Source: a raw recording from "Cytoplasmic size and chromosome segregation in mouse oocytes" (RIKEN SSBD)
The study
The authors halve or double the cytoplasm of mouse oocytes, film controls alongside, and ask whether cytoplasmic size affects the acentrosomal spindle and chromosome segregation in meiosis I.

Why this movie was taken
It is one of many raw recordings in that comparison; the file name points to Figure 1C. Whether this oocyte is halved, doubled or control was not recorded, nor was the stage at the first frame. Left: confocal fluorescence, a maximum projection of 11 planes 4 µm apart. The archive names no markers; green (EGFP channel) is probably spindle microtubules and magenta (mCherry channel) probably chromosomes, both inferred. Right: transmitted light, middle plane only. 162 frames, about 5.17 min apart, 0 to 832 min; 34 are missing and black. 0.119 µm per pixel, each panel 53 µm wide, so the whole cell need not be in view. Jumps of the whole field are probably re-centring by the microscope. Images are smoothed, gamma 0.8, with one fixed contrast per channel, so a weak channel can show mostly background; bleaching is uncorrected. Projection hides depth.

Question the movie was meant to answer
How do the spindle and chromosomes behave over time in an oocyte of a given cytoplasmic size?

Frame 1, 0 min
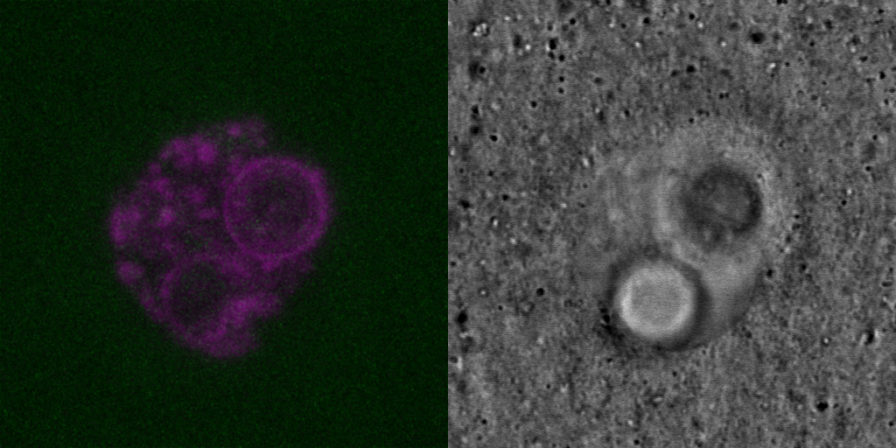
This is a fully grown mouse oocyte still in prophase I arrest, with germinal vesicle material intact. In transmitted light, a smooth nuclear area at least 25 µm across lies in granular cytoplasm and holds two large spherical nucleoli, focused at different depths. The chromosome marker wraps one nucleolus in a nearly complete shell, outlines the other more weakly, and lies elsewhere in clumps. Such shells resemble the "surrounded nucleolus" state, which in other work accompanies transcriptional silencing and competence to mature. Fully grown oocytes often have one dominant nucleolus, so two nuclei lying partly over each other are possible; no boundary between them is resolved here, nor are individual bivalents.

The probable microtubule marker shows only a dim, even signal, with no spindle or distinct asters; weak expression could also hide a sparse network.

Normally, Cdk1 activation breaks down the nuclear envelope and the chromosomes condense. Lacking centrioles, the oocyte builds its spindle from many microtubule-organizing centres and from microtubules nucleated around the chromosomes. Bivalents then align, the spindle moves to the cortex, and homologues separate as a small polar body is extruded.

The experiment asks whether cytoplasmic volume, which supplies and dilutes spindle and checkpoint factors, changes this process. Cytoplasm fills even the corners of the field, whose diagonal is about 75 µm. A round cell must therefore be about that wide or more, which argues against halved cytoplasm but cannot separate a control (70–80 µm in mouse, PMC4728387) from a doubled oocyte.

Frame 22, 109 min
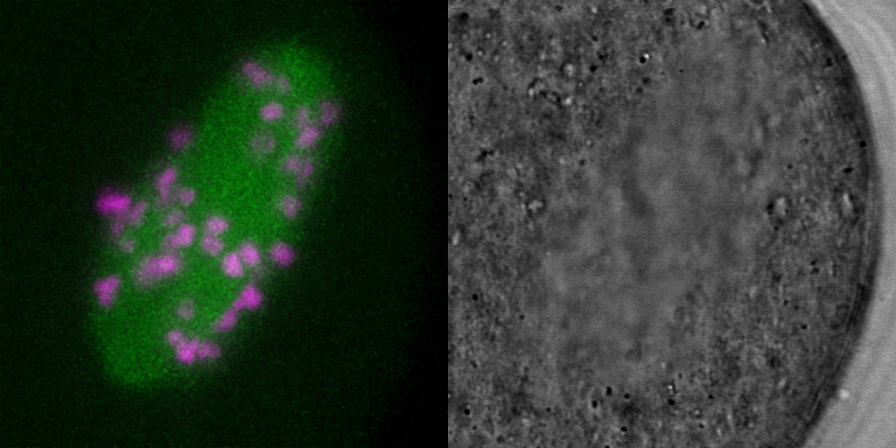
The oocyte leaves prophase arrest and reaches prometaphase I, carrying two nuclei rather than one. From 16 to 31 min the germinal vesicle material is a pair of abutting, roughly round nuclei, each with its own large nucleolus, meeting at a notch and spanning well over 30 µm together. The likeliest origin is fusion of two nucleated oocytes, which would double cytoplasm and chromosomes together; a naturally binucleate oocyte is the alternative.

Both nuclei break down between 31 and 41 min, as expected when shared cytoplasm activates Cdk1, and each leaves its own dense chromatin cluster. The probable microtubule signal first strengthens between the two clusters, then surrounds the separating bivalents by 72 min, merging both sets into one assembly. By 109 min it is an elongated mass roughly 45 µm long, without focused poles, perhaps partly because the chromatin masses began end to end.

About 35 chromosome bodies can be told apart along it, and some overlap, where a single mouse oocyte should have 20 bivalents. This fits two complements, near 40. They are not yet aligned.

Cortex is now visible: its arc suggests a diameter near 90 µm, as expected for doubled cytoplasm, though a short arc is weak evidence.

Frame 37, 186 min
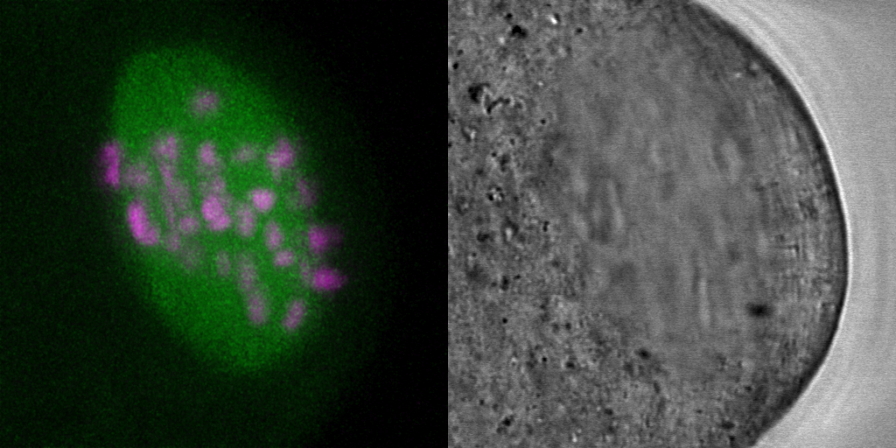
The spindle becomes more clearly bipolar and its bivalents start congressing, still in prometaphase I. Until about 134 min bivalents lie almost end to end; by 160 to 186 min they have drawn into a broad, oblique belt, leaving both ends largely free, with one bivalent still toward one pole. The two nuclei's chromosomes are now mixed on a single spindle, with no sign of two separate plates. The probable microtubule mass shortens from about 45 to 40 µm and widens into a barrel. Several bivalents are drawn out along its axis, some as thin strands, probably because homologues are being pulled toward opposite poles; kinetochore attachments are not visible. There is no tight metaphase plate.

The spindle gradually turns, though rolling of the whole oocyte could contribute. It lies side-on to the cortex, and granules have largely cleared between them.

The cortex over it becomes steadily more curved, its arc falling from about 90 to 65 µm as the spindle and its clear zone come to lie beneath. The oocyte filled a field 75 µm across its diagonal at the start, so this is probably local outward bulging over the spindle, not the cell's true size.

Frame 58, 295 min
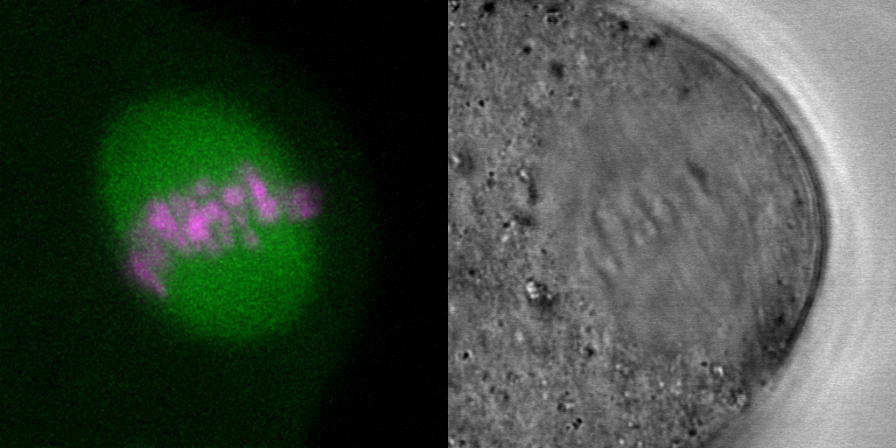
The bivalents congress into a metaphase I-like plate as the spindle becomes shorter and rounder. Until 222 min they stay in a broad oblique belt, some still stretched into strands. By 258 min most have gathered near midspindle, leaving two toward one pole, and by 295 min all resolvable bivalents lie in a slightly bent band about 8–10 µm thick, with some still at the spindle's edges. Balanced pulling on homologous kinetochores, aided by chromosome-arm motors, is probable; attachments are not visible.

The microtubule mass shortens from about 41 µm at 222 min to 32 µm with little widening, staying about 23 µm wide with broad poles. Such width suits a plate that must hold about twice the usual number of bivalents; in fused mouse blastomeres chromosome number also sets spindle width (PMC4757572). Tilting in depth could exaggerate the shortening.

The spindle still lies side-on near the cortex, with no homologue separation more than four hours after nuclear breakdown, so checkpoint signalling may persist. The cortical arc over it still implies only about 60 µm, probably because the spindle keeps this cortex locally bulged.

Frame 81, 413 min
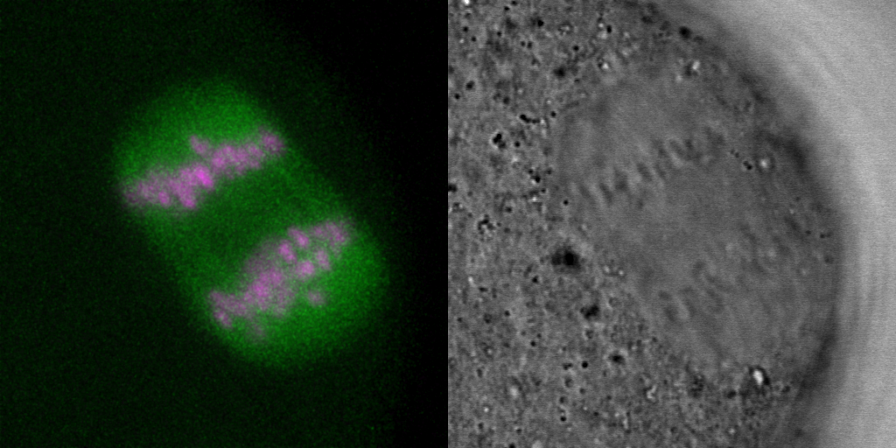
The oocyte enters anaphase I: homologues separate between 398 and 413 min, about six hours after nuclear breakdown, towards the early end of the usual range. Before that, the plate holds with no lasting separation and gradually tightens, while the spindle settles to about 28 by 23 µm, wide for a mouse oocyte as two chromosome complements would require. A peripheral bivalent on the cortical side, still outlying at 372 min, has joined the plate by 393 min. This fits a checkpoint satisfied late, after which APC/C activity frees separase to cleave arm cohesin; none of this is imaged. Doubled chromosomes have not visibly prolonged the wait.

Two chromosome sets now stand about 15 µm apart, forming matching comb-like rows in transmitted light, with no visible laggard between them. The spindle lengthens to about 36 µm, so elongation and chromosome movement toward the poles both contribute. Microtubule signal thins between the sets, probably as kinetochore fibres leave a sparser midzone.

The spindle remains oblique, nearly side-on to the cortex, with one set closer to it. No furrow or polar body is visible.

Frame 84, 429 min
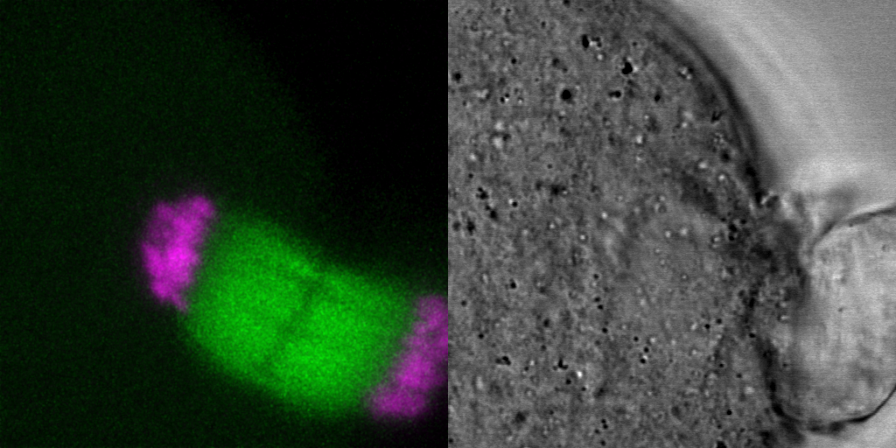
The oocyte passes through late anaphase and begins cytokinesis, partitioning homologues between egg and first polar body. Chromosome movement is fastest at first: the sets go from about 15 to 26 µm apart by 419 min, then slow to about 31 µm, compacting into dense plates. Signal beyond the chromosomes disappears while the whole spindle lengthens little, so movement to the poles dominates. Microtubules refill the midzone brightly, crossed by a narrow dark line, probably dense antiparallel overlap that excludes the probe.

At 419 min the cortex bulges on both sides of a cleft near midspindle. By 424 min the inner bulge has subsided while the outer one grows. Chromatin-derived Ran-GTP probably induced both bulges, with one winning, as in side-lying meiosis II spindles. The spindle bends and turns so that the inner set moves deeper and the outer set enters the clear protrusion. This resolves the side-on orientation late, but rolling may contribute. Microtubules still span the neck, so abscission is not shown; no laggard is visible.

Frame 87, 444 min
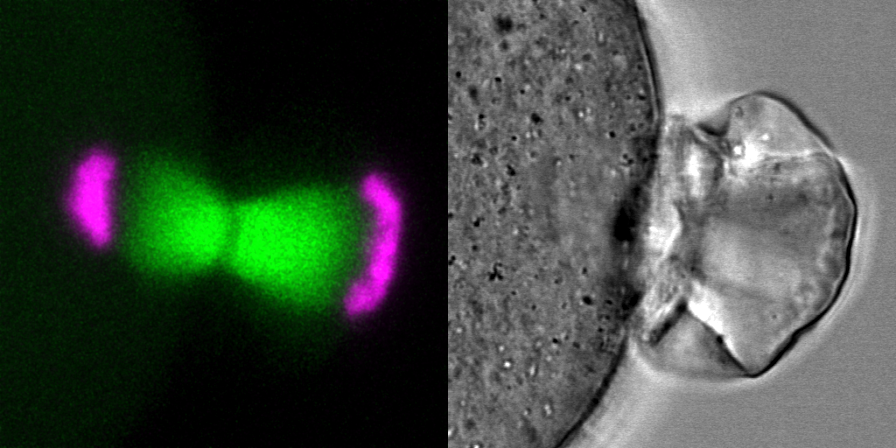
The oocyte is cutting off its first polar body. A contractile ring, probably RhoA-driven actomyosin, pinches the midzone from about 14 µm across to 11 µm at 434 min and 7–8 µm now, gathering its microtubules into a bow-tie. The narrow dark line persists at the waist, as expected of overlap maturing into a midbody. Microtubules still cross the neck, so abscission has not occurred.

The chromosome sets separate only slowly now, from about 32 to 35 µm. Microtubule signal fades beside both, probably as kinetochore fibres finish disassembling. The inner set is a compact plate, while the outer one curves along the polar body's far cortex. The spindle now lies nearly perpendicular to the cortex.

By 444 min the polar body, smooth at 434, has angular, clear side lobes, probably blebs pushed out by cortical contraction. At about 34 µm wide including these lobes, it is broad, but its volume is unknown.

The cortex beside the neck is now much flatter than it was over the metaphase spindle. The spindle had therefore probably bulged it locally, so the earlier tight arcs understated the oocyte's size.

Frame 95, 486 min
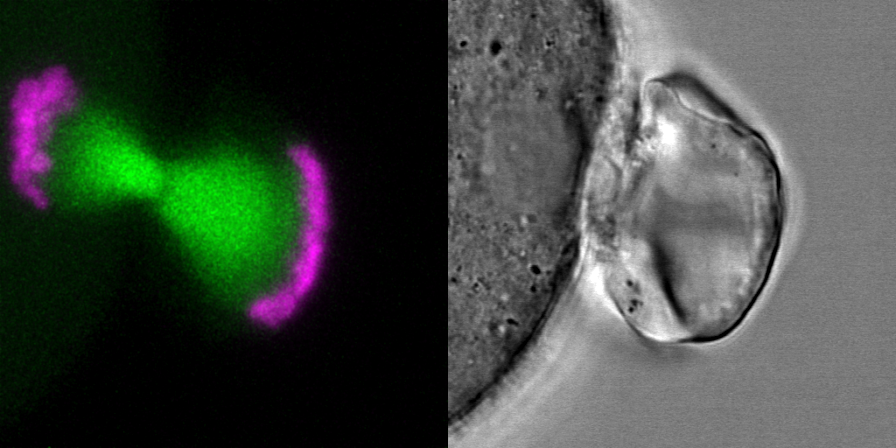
The oocyte narrows its cytokinetic bridge and begins leaving anaphase/telophase I. The ring tightens more slowly now, from 7–8 µm at 444 min to about 5 µm at 470 and 3–4 µm at 486, probably because it is compacting a dense midzone bundle into a midbody. Microtubule signal still spans the waist, so abscission is not shown. The sets stay about 35 µm apart, so poleward separation has stopped.

The inner set remains a compact plate until 470 min, then by 486 spreads from about 12 to 16 µm and looks lumpy and dimmer. Its chromosomes are probably loosening from the anaphase cluster as Cdk1 activity recovers for meiosis II; bleaching, rotation or partial decondensation could contribute. No meiosis II spindle surrounds them yet. The outer set thins and lengthens to about 23 µm along the polar body cortex.

Clear blebs come and go on the polar body, which is smoother by 486 min, suggesting its cortical contractility is settling.

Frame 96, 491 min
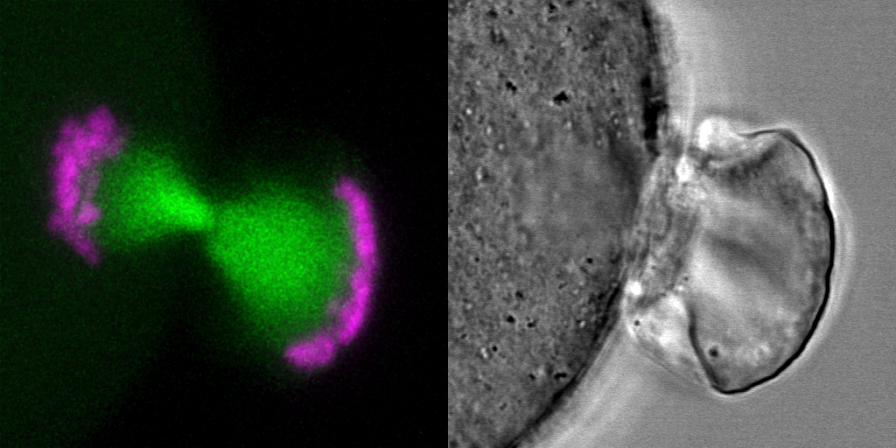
The oocyte remains in late telophase I, still joined to its polar body, while both chromosome sets continue to loosen. The inner set lengthens slightly, from about 16 to 18–19 µm, and small gaps open between its lumps. The outer set, until now a nearly continuous band, shows a gap near one end. Individual chromosomes are probably coming apart after anaphase clustering, perhaps as Cdk1 activity recovers, though a slight turn could also expose gaps. No new spindle surrounds either set.

The sets stay about 35 µm apart and the waist about 3 µm wide, so ingression has almost stalled at the compacted midzone bundle. Microtubule signal dims and spreads in the polar body half but still tapers brightly into the neck from the oocyte side; abscission is not shown.

Clear lobes flank the neck and the polar body is angular again, so my suggestion that its contractility was settling was premature.

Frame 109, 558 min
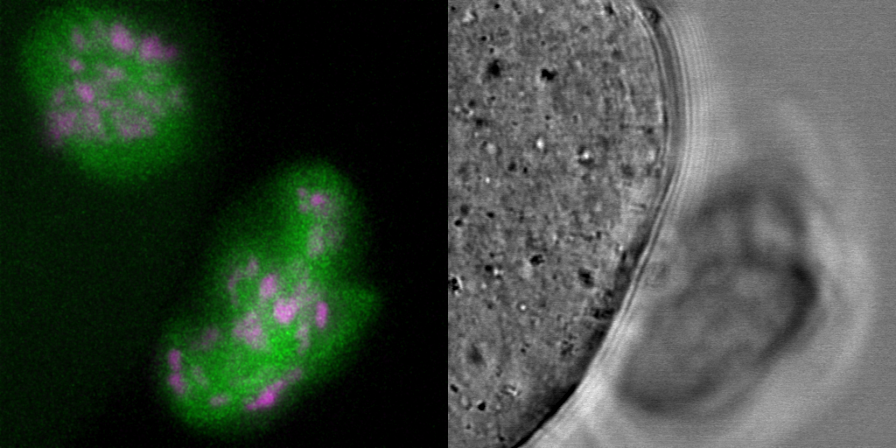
The oocyte leaves telophase I and enters prometaphase II without visibly reforming a nucleus, which supports my earlier suggestion that Cdk1 activity was recovering. The bright midzone bundle fades and the waist thins until only a faint thread joins the two halves at 512 min. No link is visible at 522 min or later, so abscission is probable, though a thin remnant or one out of plane could persist.

Meanwhile the probable microtubule signal surrounds the oocyte's chromosomes, which have scattered through a rounded mass about 20 µm across, just beneath the cortex. This probably reflects reassembly around chromatin, as in meiosis I. No poles or plate are evident.

The polar body's chromosomes also break from their curved band and scatter through an irregular microtubule mass about 35 µm long, probably because inherited cytoplasm supports a parallel meiosis II-like state; some of that signal may be unpolymerised probe. The polar body is smooth at 512 min, then by 522 min a crease crosses it and one half is lobed along its edge, perhaps through renewed cortical contraction or incipient fragmentation; division is not shown.

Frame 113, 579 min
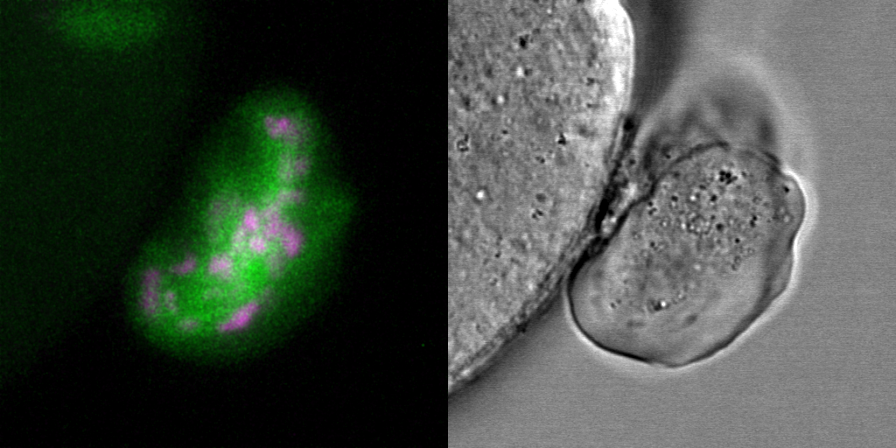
The oocyte shows no visible progress toward metaphase II. Through 568 min its chromosomes stay scattered in a microtubule-rich mass still about 20 µm across, with no plate or poles, so prometaphase II continues. By 579 min re-centring leaves only the edge of that mass in view, so its chromosomes can no longer be followed.

The polar body reorganises modestly. Several central chromosomes draw closer together and the probable microtubule signal brightens around them, perhaps through chromatin-driven assembly. Others remain at both ends and along the outer edge, so no functional spindle or plate is evident.

With focus now on the polar body, it has a sharp, mostly smooth outline about 31 by 20 µm, inherited granules, and a blurred lobe at another depth that overlies one chromosome group. The 35 µm "microtubule mass" I described therefore largely traces the polar body itself and probably includes much unpolymerised probe. The crease that appeared at 522 min now marks the fold between body and lobe, so it is a lasting change of shape; continuous signal into the lobe gives no sign of fragmentation.

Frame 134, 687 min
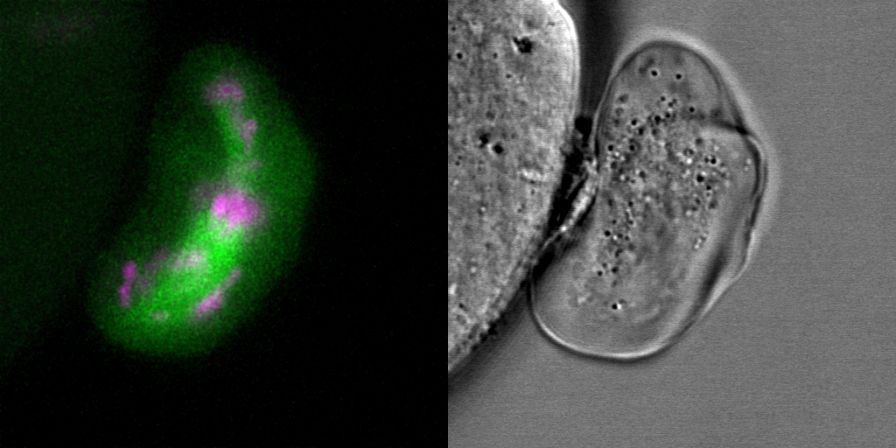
The polar body's chromosomes and microtubules slowly reorganise without forming a recognisable bipolar spindle. Central chromosomes coalesce into a compact clump about 6 µm across by 651 min, then change little. The probable microtubule signal gathers into a thick bundle running from this clump toward the end of the polar body opposite the folded lobe, and a thinner strand links it to chromosomes within the lobe. The former neck lay midway along the concave side facing the oocyte, so the bundle is probably newly organised around chromatin, not a remnant of the midzone. Motors and crosslinkers are probably bundling microtubules and drawing chromosomes together, though chromatin clumping as the cell declines could contribute. Outlying chromosomes barely move, so alignment fails, perhaps because this inherited cytoplasm cannot organise poles.

The far lobe comes into focus, holding granules and continuous signal, so the polar body is about 39 by 22 µm; my 31 µm length missed the lobe. That is large for a first polar body, but its depth is unknown.

The oocyte's spindle has almost left view, so its meiosis II progress cannot be judged.

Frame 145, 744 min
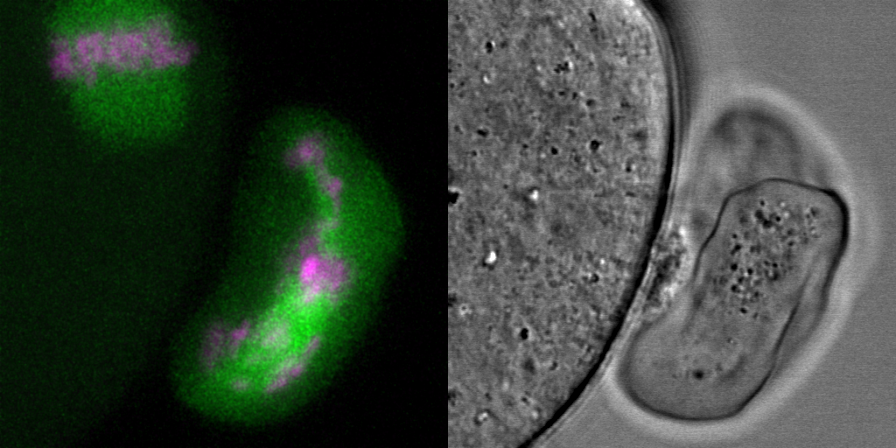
The oocyte has reached metaphase II, while its polar body has not. Re-centring and a focus change by 744 min bring the oocyte's chromosomes back into view as a straight plate about 17 µm long and 5 µm thick across a broad, barrel-like spindle; only one half-spindle, about 10 µm long, is fully visible. Balanced kinetochore pulling probably holds the plate. Alignment happened unseen after 568 min. The spindle axis runs along the nearby cortex, the usual orientation in mouse eggs, where Emi2 is known to hold metaphase until fertilisation; arrest here is not yet shown.

The polar body keeps its bundle, clump and scattered chromosomes, and small changes in the clump could be rotation or focus. Its smaller in-focus outline reflects the new plane. Inherited cytoplasm apparently sustains microtubules but not alignment.

The long cortical arc, now with no spindle pressing beneath most of it, fits a diameter near 100 µm. That is what two 75–80 µm oocytes would give if fused, in keeping with the two nuclei seen at the start, though local flattening could mislead.

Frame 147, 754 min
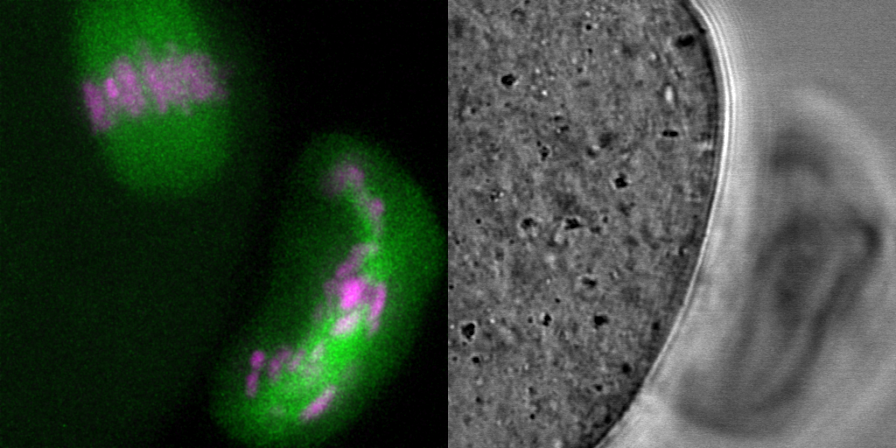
The oocyte holds metaphase II, and the interval shows no chromosome separation or spindle elongation. Re-centring brings more of the spindle into view: one broad, rounded half-spindle extends about 13 µm from the plate's midline, so my 10 µm figure was a little low, and the other half still runs out of view. The plate stays about 17 µm long but now resolves into separate chromosomes, many elongated along the spindle axis. This fits sister kinetochores under opposing tension, which is not imaged directly. Ten minutes is too short to establish arrest.

The polar body's arrangement also persists. Its central "clump" abruptly resolves by 749 min into several closely spaced chromosomes as focus shifts, then holds that pattern. Its coalescence was therefore less complete than I described, which weakens the suggestion of chromatin clumping during decline.

The oocyte's cortical arc now implies a diameter of roughly 100 µm or more, again favouring doubled cytoplasm, although a partial arc cannot settle it.

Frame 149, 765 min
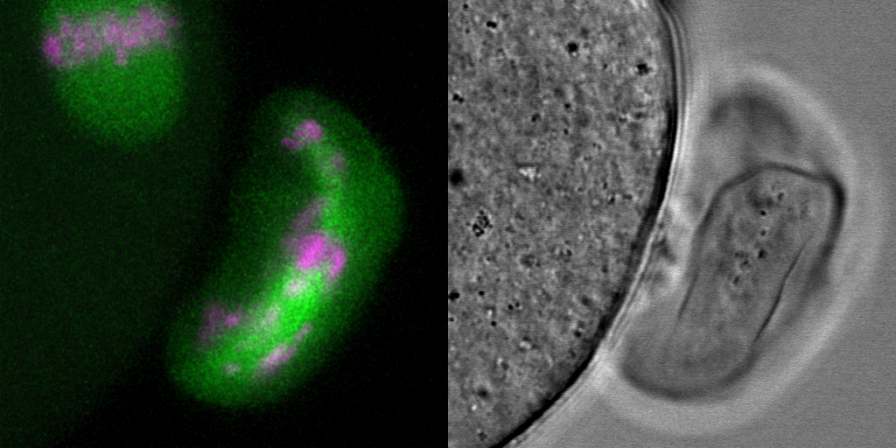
The oocyte stays in metaphase II. Its chromosomes hold a plate about 16–17 µm long, with no sister separation, and the visible half-spindle remains about 13 µm from plate to pole. Balanced kinetochore forces, with Emi2 probably restraining APC/C as in other mouse eggs, could maintain this state, but some 20 minutes of observed stability still does not establish arrest. The plate's individual chromosomes look less distinct as focus shifts, which is not evidence of reorganisation.

The polar body also makes no visible progress. Its thick microtubule bundle persists and its chromosomes remain scattered. Several that were separate at 760 min blur together by 765, as granules and a sharp fold come into focus in transmitted light. This apparent clumping therefore probably reflects depth, and the polar body still measures roughly 39 by 20 µm.

The oocyte's arc still fits a diameter near 100 µm, consistent with doubled cytoplasm but not proof of it.

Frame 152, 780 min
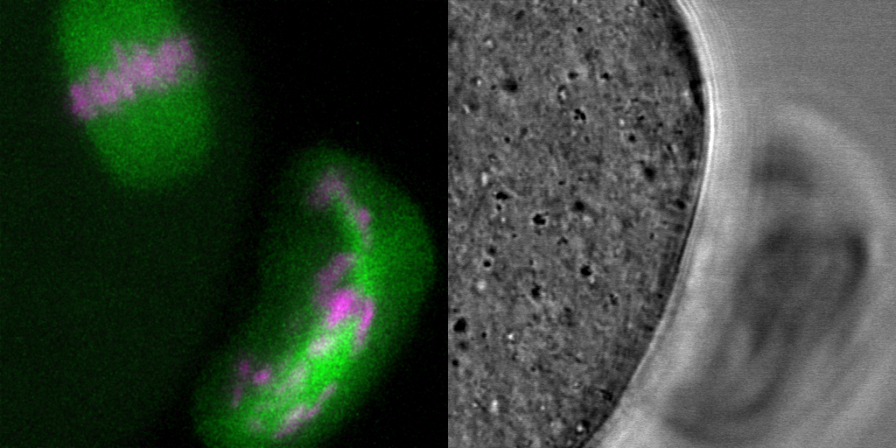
The oocyte holds metaphase II, with still no sister separation or spindle elongation some 36 minutes after its plate came into view. As more of the spindle enters view, the plate, about 16 µm long and 5 µm thick, shows microtubule signal on both sides: one half-spindle reaches about 13–14 µm from midplate to pole, and at least 9 µm of the other is visible. Chromosomes again project in fine teeth along the spindle axis, as expected of sister kinetochores under opposing tension. This supports a stable bipolar spindle, though arrest needs longer observation.

The polar body keeps its thick bundle and unaligned chromosomes. Chromosomes at the end opposite the folded lobe resolve again into short pieces by 770 min, as they had before blurring at 765, and the central group later shows separate rods. Transmitted light shifts focus too, so depth or rotation explains this better than dispersal.

The oocyte's arc still fits a diameter near 100 µm, consistent with doubled cytoplasm; the whole cell remains out of view.

